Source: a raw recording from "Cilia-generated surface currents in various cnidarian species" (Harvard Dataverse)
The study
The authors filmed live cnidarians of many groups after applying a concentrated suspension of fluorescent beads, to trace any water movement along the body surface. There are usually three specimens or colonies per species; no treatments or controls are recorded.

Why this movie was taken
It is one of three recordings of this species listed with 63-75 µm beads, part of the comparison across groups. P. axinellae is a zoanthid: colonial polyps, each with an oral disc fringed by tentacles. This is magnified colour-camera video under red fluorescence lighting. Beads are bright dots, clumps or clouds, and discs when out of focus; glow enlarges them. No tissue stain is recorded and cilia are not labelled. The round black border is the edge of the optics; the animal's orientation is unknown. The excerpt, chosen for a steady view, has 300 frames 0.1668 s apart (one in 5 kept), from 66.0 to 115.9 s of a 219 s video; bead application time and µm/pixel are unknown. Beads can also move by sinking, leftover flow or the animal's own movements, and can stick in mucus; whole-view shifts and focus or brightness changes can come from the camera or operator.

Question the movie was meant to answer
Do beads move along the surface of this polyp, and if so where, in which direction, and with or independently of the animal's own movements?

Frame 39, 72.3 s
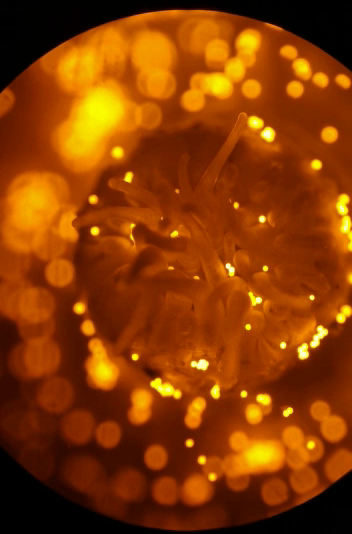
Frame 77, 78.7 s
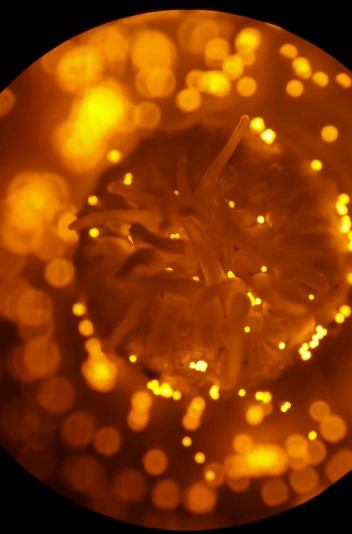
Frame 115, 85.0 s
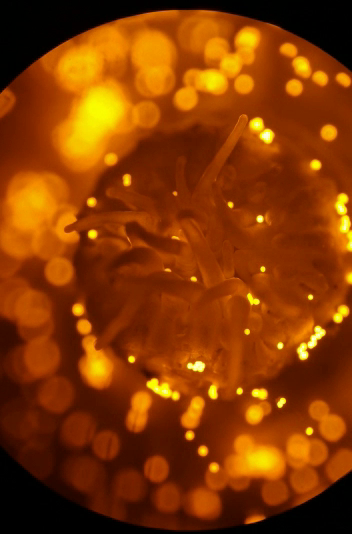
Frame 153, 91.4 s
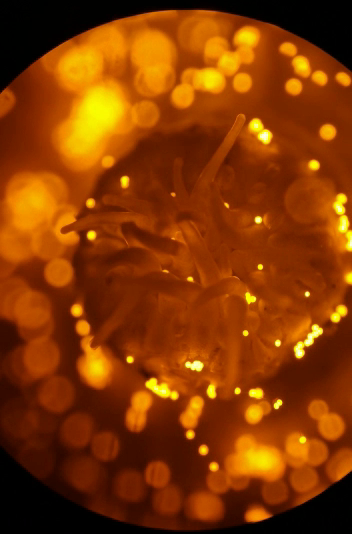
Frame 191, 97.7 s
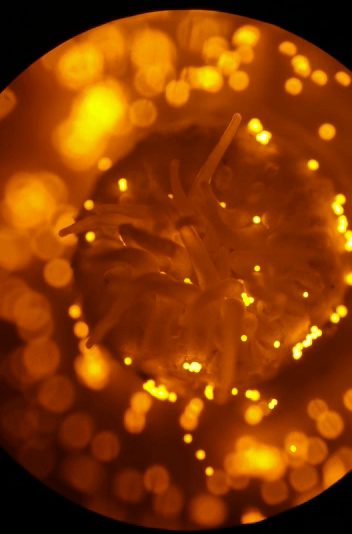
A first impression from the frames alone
The bead file is kicked outward, then its swings shrink like a ring-down in two directions. The file takes an abrupt outward step at about 69-70 s, reaches its outward limit near 74.5 s, then swings in, out and in again. Rough contact-sheet readings of the innermost bead give successive radial excursions of about 32, 19, 10 and 5 close-up pixels, so each is about half to 60% of the one before. Turns are about 12 s apart. Its sideways position swings with the same period, so the path is a narrow, closing loop. The notes report shrinking swings but not this near-geometric decay or the two-axis loop. A small strand in water should be overdamped and should not ring, so the timing is more likely set by bulk fluid. One guess is a weak internal wave between layers of slightly different density, made by the added suspension or by lamp warming; another is a decaying eddy. Either would produce reversing bead motion easily mistaken for the animal's activity.

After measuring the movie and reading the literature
Bead string snaps free, then sways slowly
In one recording, a string of three beads beside a zoanthid polyp jumped outward within a second and then swayed slowly for about 40 seconds, most likely because a loosely held thread slipped free and was then pushed about by slow local movement of the water, a cause that was not tested.

What could not be tested comes first. No water speed was measured at the string's depth, mucus is unlabelled, there is no inert or dead control, and only 50 s of a 219 s video was available. This is one event in one file of three beads, in one of three movies.

The event itself is real. At 69 s all three beads twitch back slightly and shoot outward, 6.4-8.1 px in two thirds of a second, while the median tracked feature moves 0.26 px. In a search of the whole clip only these beads moved that fast. The innermost then turns at 74.5, 88.9, 100.4 and 111.7 s, with excursions of 16.1, 9.3, 5.0 and 2.5 px. The first reader's numbers are right for that bead.

The ring-down is not established. Near-halving holds in one of three beads and one direction; the outer bead's sideways swings grow before they shrink. Decay times scatter, and an undamped swing plus drift fits the y motion of the inner two beads slightly better, though it fits worse in x and for the outer bead. The first excursion includes earlier drift and later creep.

Nor does the kick clearly start the swing. A lone bead about 100 px away did not jump, yet turned at 67.5 s and again at 86, 97 and 108 s. That first turn is only 1.5 s into the clip. The link between lone bead and file is suggestive: r 0.87 to 0.96 depending on how drift is removed, with chance levels of 0.053 and 0.002.

The reader's physical argument stands up better. The jump relaxes within 0.4-0.65 s without overshoot, so the string should not ring at 24 s; something slower must move it. I infer a loosely tethered string that slipped free and then followed slow local water movement. Elastic recoil, mucus and the source of the movement are unseen. Slow rim or tentacle motion is a live rival, because some rim features move in step with the file at smaller size. A dish-wide wave is unlikely, since strong swings are confined to the lower right and one blurred bead at another depth kept moving inward while the file turned outward; many other beads may simply be stuck.

The other two movies give a weak negative. The source paper reports no surface flow in Parazoanthus and, in passages found, does not mention this event. The nearest opened relative is abrupt recoil on elastic mucus strands in pig airways. What remains is a modest caution: a reversing bead string here need not mean ciliary flow.

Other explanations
- Decaying eddy or lamp-driven convection near the rim: a specific form of the forcing in the best explanation, about 30% on its own. For: local, two-direction, lagged. Against: decay is not consistent across beads. Not tested.
- Slow rim or tentacle motion driving the string directly or through its attachment: about 20%. For: rim features near the file correlate with it (155,381: r 0.83; 260,397: 0.80; 170,375: 0.75), at std 0.3-0.9 px against 1.96 px. Against: no rim jump at 69 s; rim motion is mainly steady drift. The tether point is not seen, so not excluded.
- Internal wave in stratified water: about 7%. For: a 24 s period needs only a very small density gradient (rough estimate). Against: strong oscillation is confined to the lower right, median amplitude 0.44 px. One blurred bead at another depth kept moving inward, about 35 to 23 px/s, at 88.4-91.7 s while the file and lone bead moved outward: 1 bead, different depth, so a layered wave survives. Many other beads may be stuck, which weakens the confinement argument.
- Ciliary current: under 3%. Against: repeated reversals; the source paper reports no surface flow in this genus.
- Camera, focus or tracking artefact: under 2%. The jump is not shared by the field and is visible by eye.
- Inertial ring-down of the string: under 3%, from its quick overdamped relaxation.

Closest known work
- PMC9060506 (passages opened), nearest: microdisks in cystic fibrosis pig airways abruptly recoil, attributed to elastic mucus strands and largely abolished by a reducing agent. Same: sudden jump of particles that look strand-held. Differs: airway, cilia-driven, centimetre recoil, mechanism tested; no slow swing. Left as new: one untested example beside a zoanthid, plus the slow reversing sway.
- PMC13111671 (passages opened): source study. Same dataset, genus and beads; reports no surface flow, does not mention this event in the passages found.
- PMC7200650 (passages opened): ciliary vortices in the boundary layer of a stony coral. Same: small-scale flow near a cnidarian. Differs: ciliary vortices, not a slow reversing sway.
- PMC4740404 (not opened, opening text only): imaging of mucus release by a cold-water coral.

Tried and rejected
- Camera shift as cause of the jump: rejected.
- Vertical bobbing at the same period: blur of the outer two beads broadens and sharpens once, with no 24 s cycle; the innermost is contaminated by a neighbouring blob.
- Sinusoid fit alone as a map of coherent motion: rejected, because drifting tracks also fit over 1.7 cycles and trackers slip on overlapping discs.
- Correlation alone as proof of shared forcing: rejected; 33 of 142 (linear) or 27 of 142 (quadratic) tracks reach r 0.8 at some lag, mostly at small amplitude.
- First cross-movie swing score: rejected, raised everywhere by whole-animal motion; replaced by a drift-corrected one.
- First passing disc: sideways position jumps between samples, so only the second is used.
- Fast-move count in other movies: dominated by transiting beads, so not usable as a snap count.

Excerpting: the clip is 50 s of 219 s, so the number of cycles, the apparent decay and the lone bead's turn 1.5 s after clip start could all be shaped by where it was cut. One frame in 5 hides detail of the jump below 0.167 s. Projection hides vertical motion and depth: the outer bead spacing changed from 15.6 to 20.5 to 15.3 px, which may be tilt. None of these would create a jump in three beads only.

